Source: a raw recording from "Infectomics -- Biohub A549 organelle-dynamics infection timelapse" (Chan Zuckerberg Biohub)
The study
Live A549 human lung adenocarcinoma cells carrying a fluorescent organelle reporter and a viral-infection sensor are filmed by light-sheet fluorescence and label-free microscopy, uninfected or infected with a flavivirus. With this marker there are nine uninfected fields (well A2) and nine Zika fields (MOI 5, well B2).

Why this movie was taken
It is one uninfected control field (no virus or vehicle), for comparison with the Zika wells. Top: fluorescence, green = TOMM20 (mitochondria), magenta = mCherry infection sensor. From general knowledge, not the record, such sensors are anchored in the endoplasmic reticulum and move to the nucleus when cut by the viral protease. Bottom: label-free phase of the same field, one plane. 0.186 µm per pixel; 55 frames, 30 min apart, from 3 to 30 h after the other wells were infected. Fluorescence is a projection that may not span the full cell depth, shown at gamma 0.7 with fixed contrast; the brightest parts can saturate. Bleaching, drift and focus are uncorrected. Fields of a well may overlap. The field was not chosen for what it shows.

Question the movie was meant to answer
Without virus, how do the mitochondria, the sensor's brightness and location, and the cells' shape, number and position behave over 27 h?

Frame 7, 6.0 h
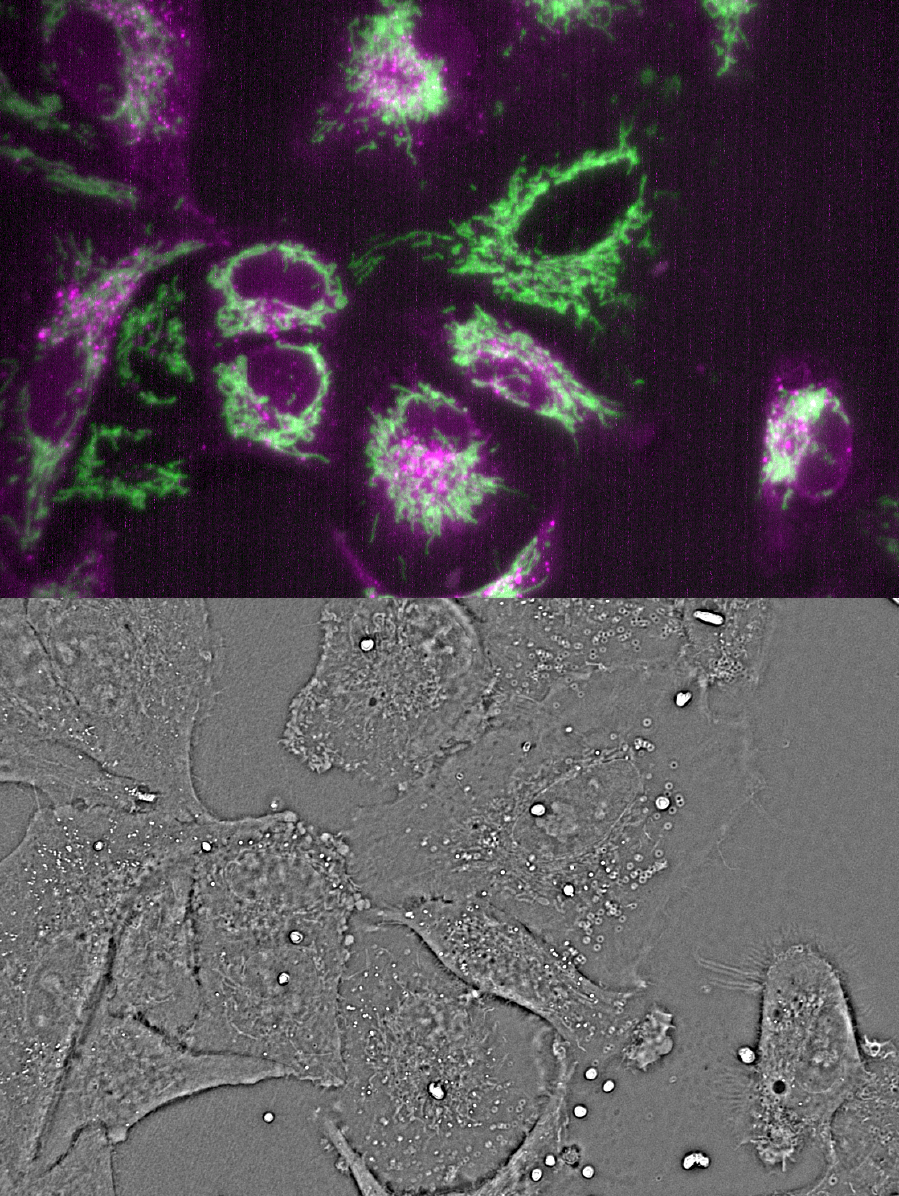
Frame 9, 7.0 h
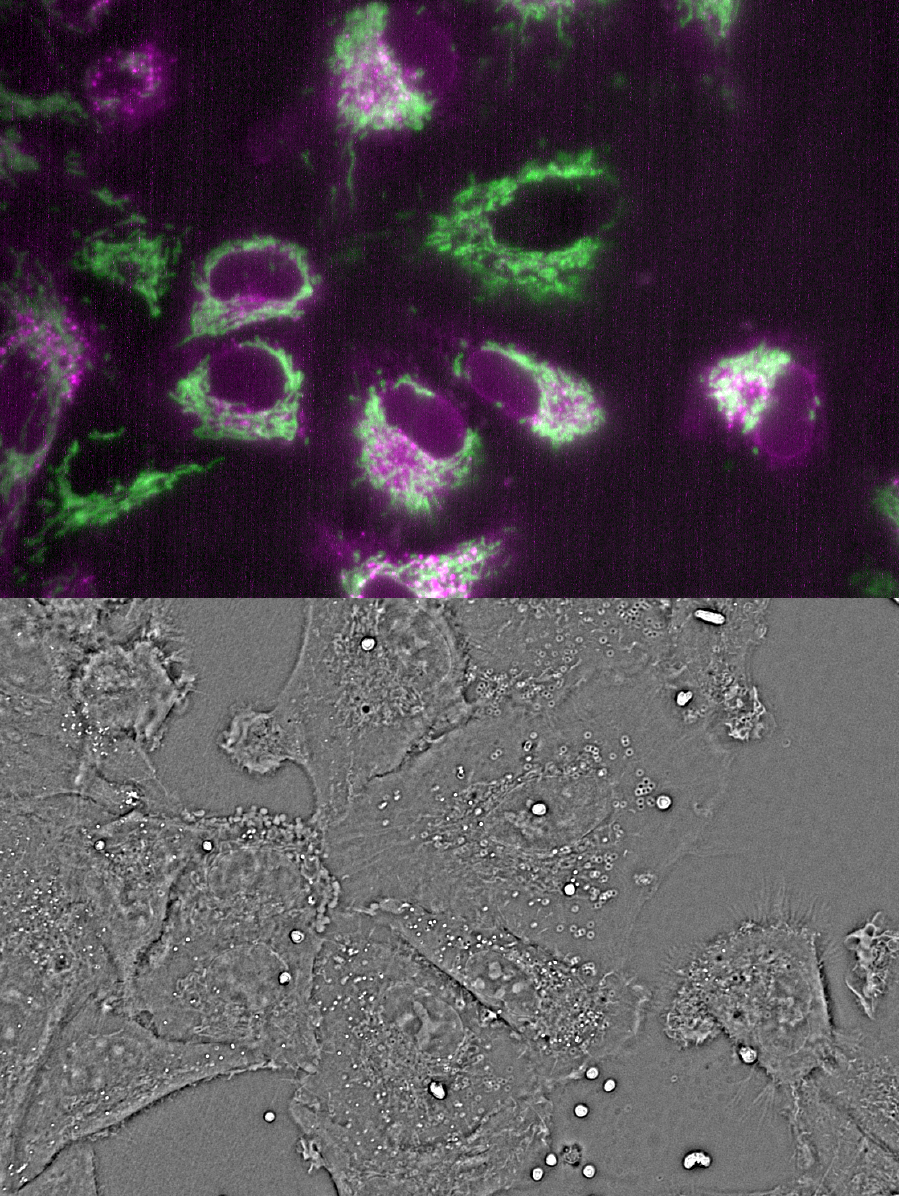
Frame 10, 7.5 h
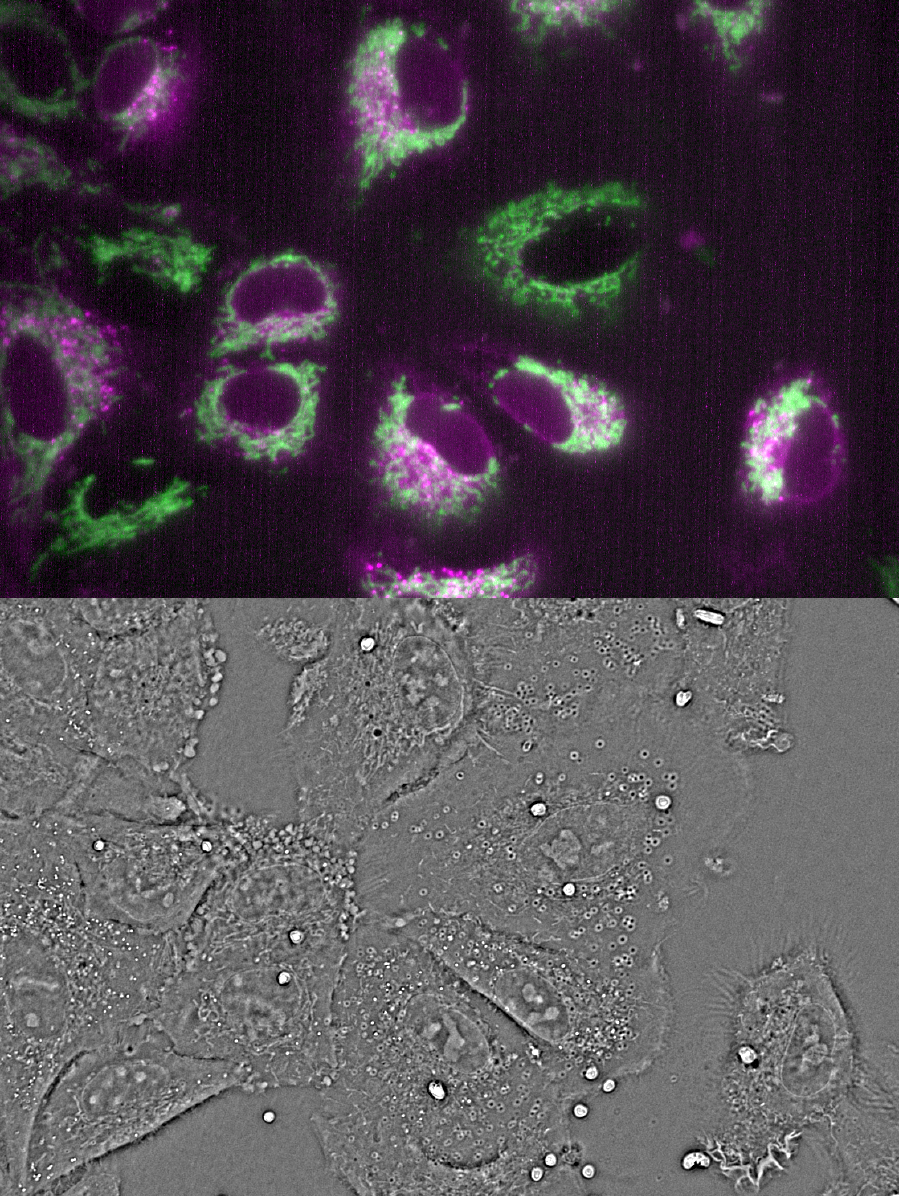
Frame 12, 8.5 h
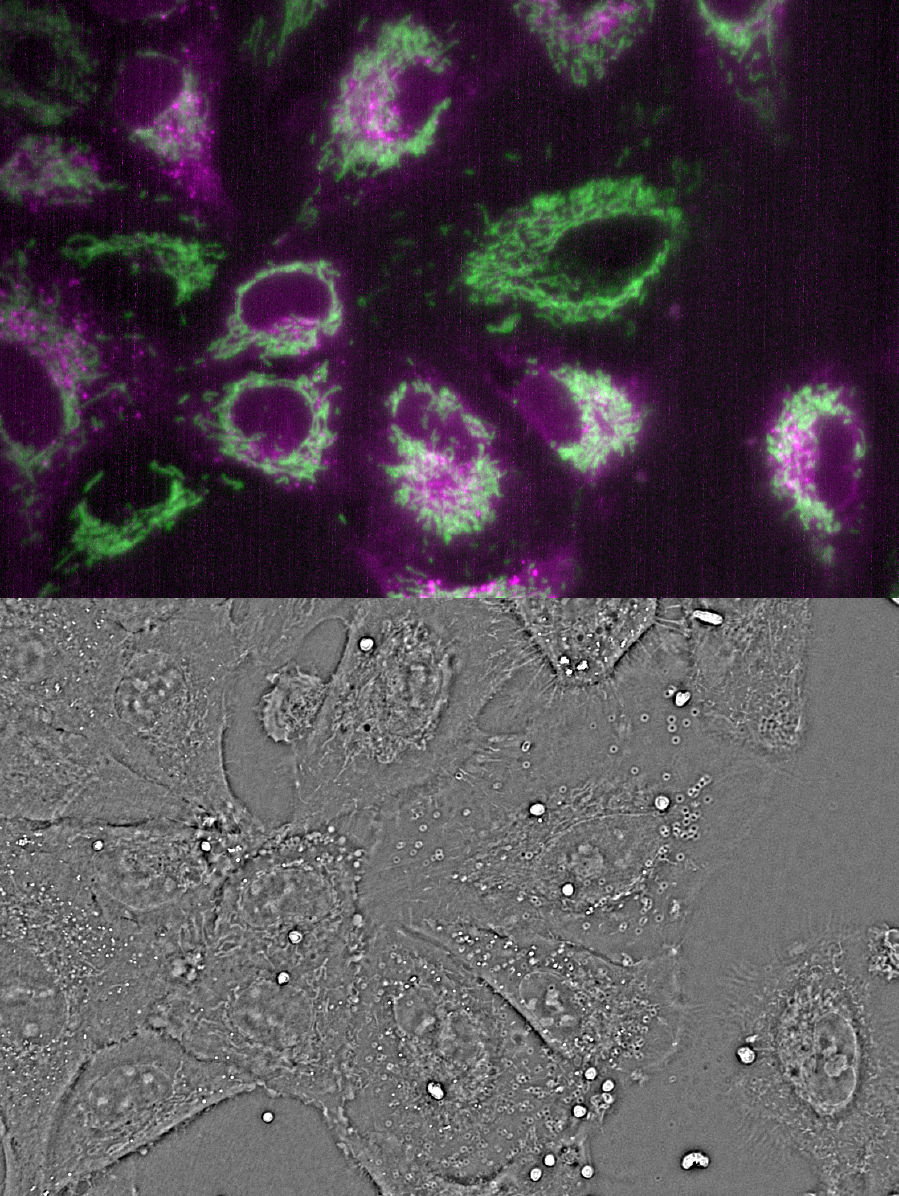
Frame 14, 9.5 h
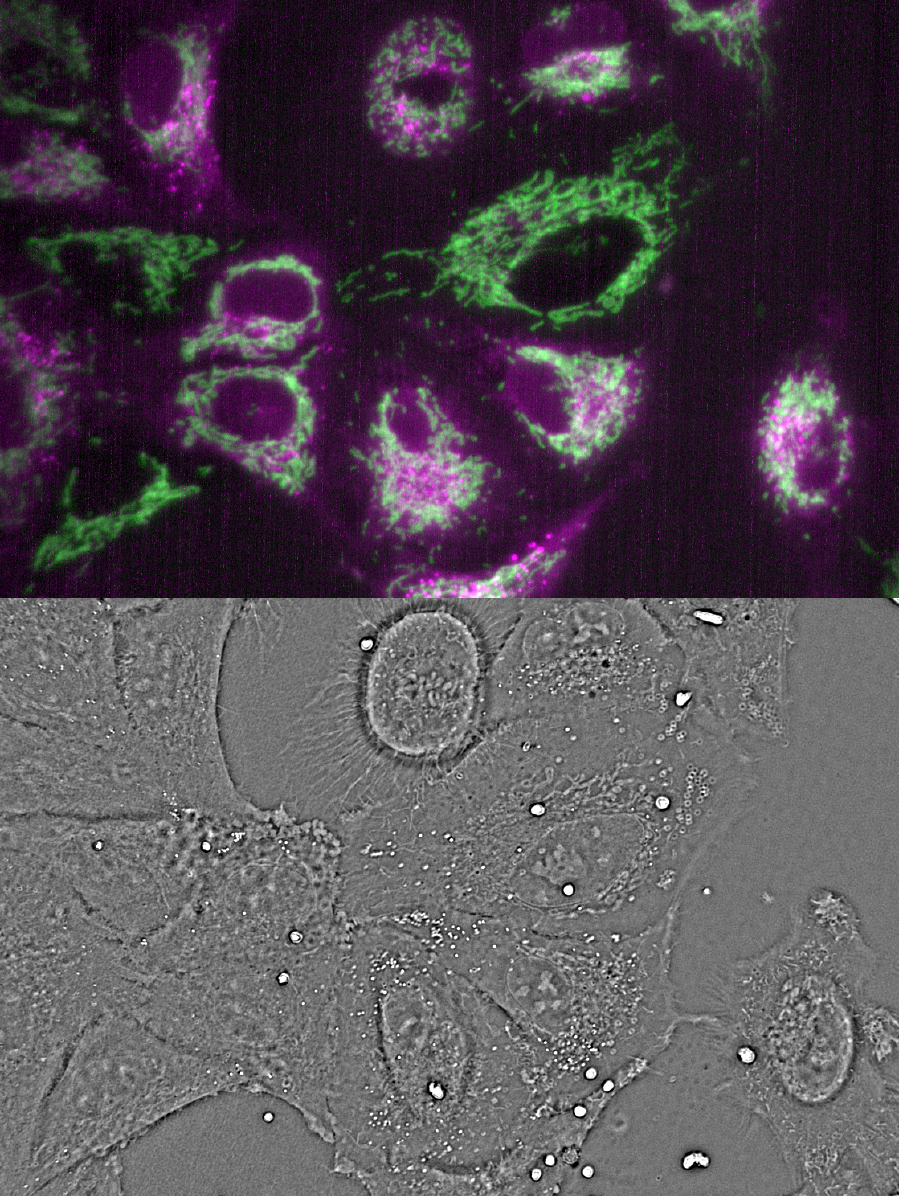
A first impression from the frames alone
A nucleus-shaped pool of mCherry exists without virus, is lost at mitosis and refills within about an hour. Haze fills sensor-bearing nuclei evenly to a sharp edge, gives way to a dark core in mitosis and reappears in daughter nuclei, yet stays near background in low-sensor nuclei. The sharp rim is hard to explain by cytoplasmic overlap alone. Background cleavage, soluble expression or weak nuclear retention are possible. The haze refills on the time scale of nuclear re-assembly, so soluble mCherry re-entering is more likely than new cleavage, but this is inference. It sets a floor for detecting early infection.

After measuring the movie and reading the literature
Uninfected nuclei hold sensor that dims at division
In uninfected lung cancer cells some of the red virus-sensor signal already lies over the nucleus, drops by about half or more as a cell divides and is back over the daughter nuclei 30 to 90 minutes later, which fits (but does not prove) a small loose pool of the protein.

Without virus this sensor should stay on the endoplasmic reticulum, yet 29 sampled sensor-bearing nuclei in three uninfected fields averaged 0.155 red beside a 0.228 ring, while nine low-sensor nuclei averaged 0.037, near background. Mitochondrial green over nuclei is only about a tenth of its ring, so bleed-through is out.

What cannot be tested comes first. There are no optical sections, blots or cleavage-resistant sensor, so location in depth, solubility and origin are inferred. The movie is a projection, and projection alone could make part of this haze: cytoplasm overlaps the nucleus, and envelope ER seen face-on gives an even disc that goes dark in mitosis and returns with the envelope. Indeed all 29 uninfected nuclei were brighter at the edge, unlike six of six translocated infected nuclei, which were brighter at the centre.

The cycle is real in the pixels. In six of six traced uninfected divisions the core lost 44-71% of its excess in one step; none of 149 steps in tracked sensor-positive nuclei fell that far, although seven fell by over 30%. The divisions were chosen for a visible dark core, and 29-56% of the excess remained. Of seven daughters from five divisions, six exceeded the mother's level and one was at 97%, 30-90 minutes after the darkest frame; rounded daughters may read high, and one later slipped below its mother. One metaphase frame went against the pattern and was set aside for overlying organelles.

One cell separates a soluble pool from envelope. In other5, frames 18 to 19, area, rim and nuclear green hold while nuclear red halves, and nucleoli vanish by eye; a neighbour is steady. The nucleus seems to drain while its membrane stays. It is a single cell, and loss of only the top and bottom envelope or a depth shift remains possible. Cytoplasmic gain is confounded by equal green gain.

I therefore favour a small diffusible pool plus envelope and overlap. Re-entry is likelier than fresh release because one interphase nucleus rose only from 0.148 to about 0.19 in 14 h, but that is one nucleus.

For scoring infection, uninfected nucleus/ring ratios reach 1.19; six translocated nuclei, picked by eye, were 2.7-6.5, and four early infected-well nuclei 0.46-0.76. Strong translocation stands clear; weak early signal may not.

The nearest opened paper, PMC9640912, notes nuclear background and blames optics. Only the division cycle of this background is left as new, and it follows from textbook nuclear transport.

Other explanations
(a) Cytoplasmic overlap/blur: contributes (29 of 29 edge-bright profiles). As sole cause about 7%: the halving with unchanged rim and area (1 cell) and green at only about 0.1 of its ring speak against it.
(b) Nuclear-envelope ER seen face-on, about 15% as main cause: predicts haze, dark core when ER leaves the spindle, and refill at envelope re-formation. The main evidence against is one cell (other5 frame 19, rim kept, haze halved). Selective loss of top and bottom envelope, or a shift of the projected depth, is not excluded.
(c) Green bleed-through: effectively excluded; 8 usable low-sensor nuclei show nucleus/ring red -0.40 to 0.15.
(d) Fresh release after mitosis instead of re-entry: about 25%; slow interphase drift (n=1) argues against it, but steady turnover could hide it.
(e) Chromosome exclusion makes the metaphase core dark: likely contributes in the 5 divisions without a nucleus-sized drained frame.
(f) Autolysosomal entry of mCherry (PMC13399571): possible origin, untested.

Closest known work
Nearest: PMC9640912 (FlavER; opened). Same: ER-anchored NLS reporter, 20 h live imaging including mock; acknowledges non-specific nuclear signal, blamed on widefield optics and corrected by an ER-marker ratio; caption says mock nuclear ratio is plotted (Fig. 7C). Differs: reports no translocation in mock; no division cycle in passages read. Left as new: only the drop-and-refill of this background through division.
PMC5850402 (opened): ZIKV-NLS-GFP in A549, same principle; mock shows no translocation; captions say nuclear/total ratio of uninfected cells is plotted (Figs 2c, 3f). No division cycle in passages read.
PMC12336820 (opened): related reporter; no cleavage band with inactive protease, which argues against background cleavage in that construct.
PMC5697845 (opened): Cre sensor; punctate background EGFP in uninfected cells but one uncleaved Cre band.
PMC13399571 (opened): unexpected nuclear mCherry in HeLa; not an ER sensor.
PMC7289584 (search abstract only): envelope breakdown and reassembly. Release and re-import of NLS proteins at division is established knowledge, not from an opened paper.

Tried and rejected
Nucleolar exclusion: infected translocated nuclei, the positive control, show no clear contrast either. Mass balance: green rises as much as red. Automated outlines: some spill, one failed; hence core discs for mitosis. other2 lower cell frame 50, still metaphase, read 0.129 excess, above its interphase 0.115; its green core (0.053) indicates overlying organelles, so frame 49 was used, a choice that favours the reading. Claim of all daughters at or above the mother: narrowed to 6 of 7. 'Emptied': narrowed, since no core reached background. Infected division judged by eye. Null test added.

